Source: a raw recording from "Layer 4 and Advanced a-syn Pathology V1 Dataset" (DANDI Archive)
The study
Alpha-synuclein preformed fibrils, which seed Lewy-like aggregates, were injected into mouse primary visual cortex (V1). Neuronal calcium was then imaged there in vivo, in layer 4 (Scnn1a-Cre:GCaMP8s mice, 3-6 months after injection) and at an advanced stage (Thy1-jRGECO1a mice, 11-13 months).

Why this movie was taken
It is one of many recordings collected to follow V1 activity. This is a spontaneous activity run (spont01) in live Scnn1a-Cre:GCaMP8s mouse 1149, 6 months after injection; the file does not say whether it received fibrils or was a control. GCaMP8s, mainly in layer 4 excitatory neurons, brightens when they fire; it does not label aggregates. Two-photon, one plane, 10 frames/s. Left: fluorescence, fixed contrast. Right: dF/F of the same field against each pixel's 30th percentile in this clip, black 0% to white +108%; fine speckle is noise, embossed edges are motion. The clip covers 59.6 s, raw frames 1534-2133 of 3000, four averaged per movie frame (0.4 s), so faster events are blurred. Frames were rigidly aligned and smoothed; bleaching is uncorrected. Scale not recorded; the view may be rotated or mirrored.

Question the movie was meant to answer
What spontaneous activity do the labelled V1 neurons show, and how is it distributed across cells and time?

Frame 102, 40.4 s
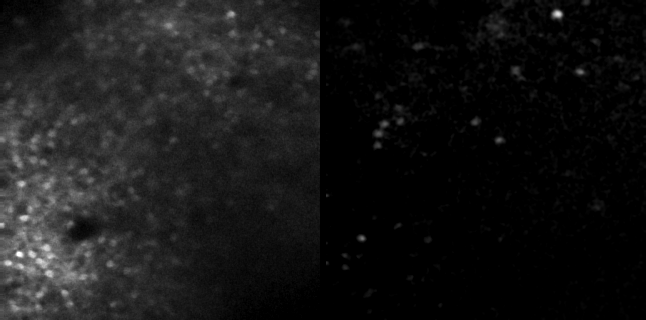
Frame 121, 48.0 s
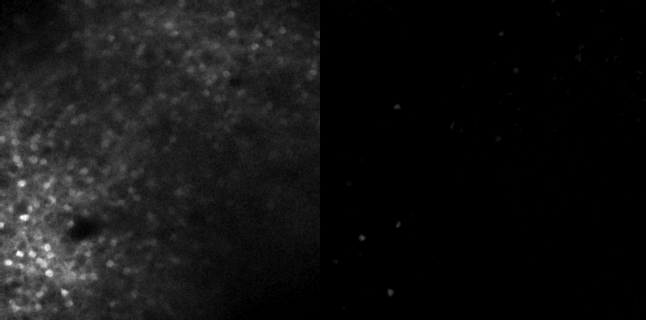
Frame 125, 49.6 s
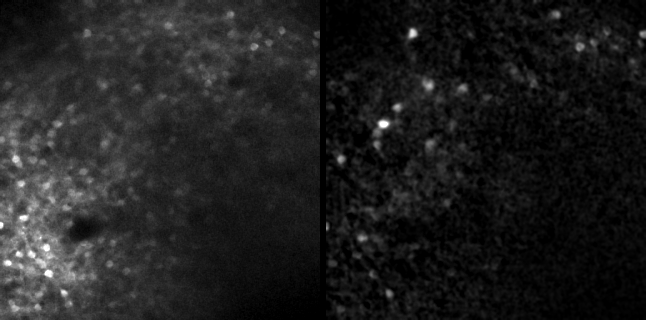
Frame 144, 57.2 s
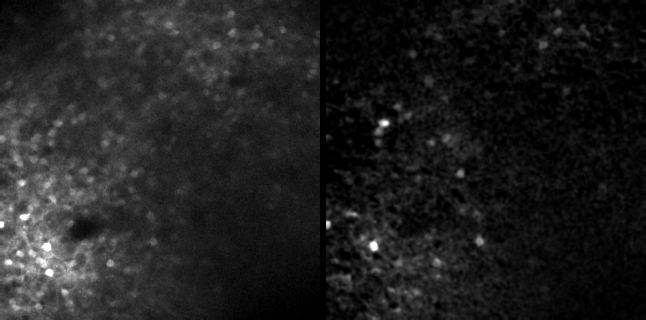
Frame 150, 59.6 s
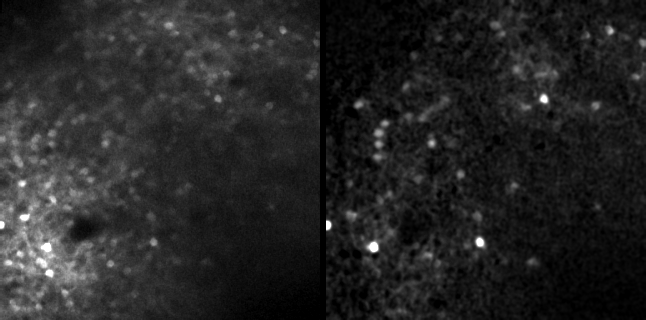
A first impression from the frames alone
The active set is carried through each field-wide lull, so the lulls do not reset the network. At 47.6-48.0 s a handful of faint spots remain. By position they match neurons active before: two strong upper-field cells from 42.4 s, a belt cell, one of the pair between the regions, and two lower-cluster cells. The belt cell and both lower-cluster cells stand out again at 49.2 s. The chain at the top of the cluster is likewise present before, during and after 52.4 s, and the bright cells of 5.2 s are those left at 6.4 s. A true down state should interrupt firing and could change which cells return. Preserved identity fits either a multiplicative drop in light laid over ongoing activity, or a neuropil lull that leaves driven cells firing. This bears directly on the unresolved cause of the dips.

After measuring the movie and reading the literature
Cells lit through lulls are probably fading
When the whole field of visual cortex dims for about a second, most of the few nerve cells that stay bright were already bright just before and fade at about their usual rate, while detected new calcium rises become rare, so the surviving spots do not show that firing carries on.

What could not be tested comes first. There is no laser record, pupil, running or field potential, so the cause of the dimming stays open, and in four of six movies the strict onset test alone does not rule out a plain loss of light.

The first reader saw a few neurons remain visible while the field dimmed, and took this to mean the active set is carried through. The spots are real: all ten at frames 120-121 were lit at 115-118. Over the seven main dips, 89 of 108 cells active inside had been active before, against 54% at matched times. But only 89 of 156 previously active cells stayed active, no more than the 61% expected without a dip. After dips 55 of 126 active cells were newcomers, against 39%. Similarity across dips is 0.31 against 0.29, with no consistent direction elsewhere. The set is neither clearly reset nor specially kept.

Does firing continue? Detected new rises fell to 0 of 24.8 expected in the main movie, and 35 of 243.8 over six. At a looser threshold main shows 17 of 88.9, so events become rare rather than absent. The loss remains when dips are defined from the other half of the field, and when more neuropil is subtracted. Light loss also hides rises: the simulated version keeps about half in main. The main movie and one other lose more than any simulated shift; the rest are less clear, the grating run least. A neuropil-only drop keeps about all rises.

Cells still lit fade at about their free rate: 0.74 left after 0.8 s in main, against 0.68 for isolated transients outside dips. Dips have a median length of 0.8 s, so residual calcium can carry a cell across. Main cells fade slightly slowly, and 15% of entries hold their level, so some firing may persist. Brighter somata lose proportionally less, unlike simulated light loss in main, though the difference at single dips is modest.

Could processing make this? Averaging four frames and rigid alignment do not create field-wide dips, but averaging can hide brief events, and the zero-clipped dF/F panel thins the visible cells. The clip is one minute of five. Shown: dips, rarer rises, enriched recent cells. Inferred: a network lull. Injection status is unknown, so nothing here concerns fibrils.

The nearest opened work reads Down states from neuropil calcium under anaesthesia; coherent V1 neuropil is also known. What is left is the layer 4 onset and identity count. No source paper was found.

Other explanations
1) Multiplicative light loss over ongoing firing, about 15%. For: dips nearly uniform, including vessel and dim tissue; noise slope 0.94-0.98; dip-by-dip, bright somata depart only modestly, 0.799 vs 0.756 at frame 18 and 0.882 vs 0.856 at frame 141, and that comparison included near-saturated cells; pure gain alone removes a median 28-62% of detected onsets in the five testable movies. Share of gain shifts with a loss at least as large as the data, strict/loose threshold: main 0/0, other6 0.05/0, other4 0.30/0.04, other2 0/0, other5 0.09/0.04, other3 untestable (23 overlapping shifts at most). Against: those shares in main and other2, and graded elasticity with saturated cells removed in 5 movies; other3 has only two low-contrast bins. The gain control for elasticity was run only on main. A mixture with some light loss is not excluded. Noise slope near 1 disfavours detector-gain change.
2) Neuropil lull with somata still firing, about 12%. Against: the additive control keeps 0.96-1.26 of onsets where data keep 0-0.31, and quiet-soma contrast falls with neuropil (log slope about 0.7). For: elasticity in main lies between the gain and additive controls, and a minority of cells hold their level in dips.
3) Axial motion or defocus, about 5%. Image similarity at dips 0.879-0.924, clip median 0.898; no structural channel, so not closed. Frames 100 and 141 show spatial gradients.
4) Display selection, a contributor: the zero-clipped panel hides all but strong cells in a dip.

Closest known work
Nearest: PMC9950142 (opened at passages). Same: two-photon neuropil calcium used to detect Up and Down states against LFP. Differs: anaesthetised somatosensory L2/3; awake and sleep states left for future work. What is left here: layer 4 V1 somatic onset counts and set identity across dips, without LFP.
PMC5519560 (opened at passages). Same: V1 neuropil fluctuations coherent over at least 200 um. Differs: L2/3, noise correlations during gratings.
PMC7259746 (opened at passages). Same: population silence in OFF periods. Differs: spikes in sleep, very few wake OFF periods by its LFP criterion.
PMC6557841 (opened at passages). Same: V1 excitatory cells coupled to network state. Differs: superficial layers, patching under anaesthesia in the passage read.
PMC8643497 (opened at passages). Same: fibril mice, raised spontaneous activity and synchrony. Differs: S1 L2/3, no lull analysis in passages read.
PMC8376248 (not opened): ensembles stable over weeks.

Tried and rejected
A quiet-contrast ratio in a check was not normalised by frame number; dropped. The first elasticity run included near-saturated cells; repeated without them. Circular-shift p-values were not relied on, because pure gain also removes onsets. My earlier statement that onsets nearly stop was too strong: they do at the strict threshold in main, but not at looser thresholds or in the grating run. My earlier claim that gain controls exclude so large a loss generally was narrowed to two movies. The faster fade in dips than in gain controls (main 0.74 vs 0.78) is small in main and is replaced by comparison with free decay. No regional lag beyond 0.04 s. Not run: spike deconvolution at 10 Hz and laser-record check, data absent.

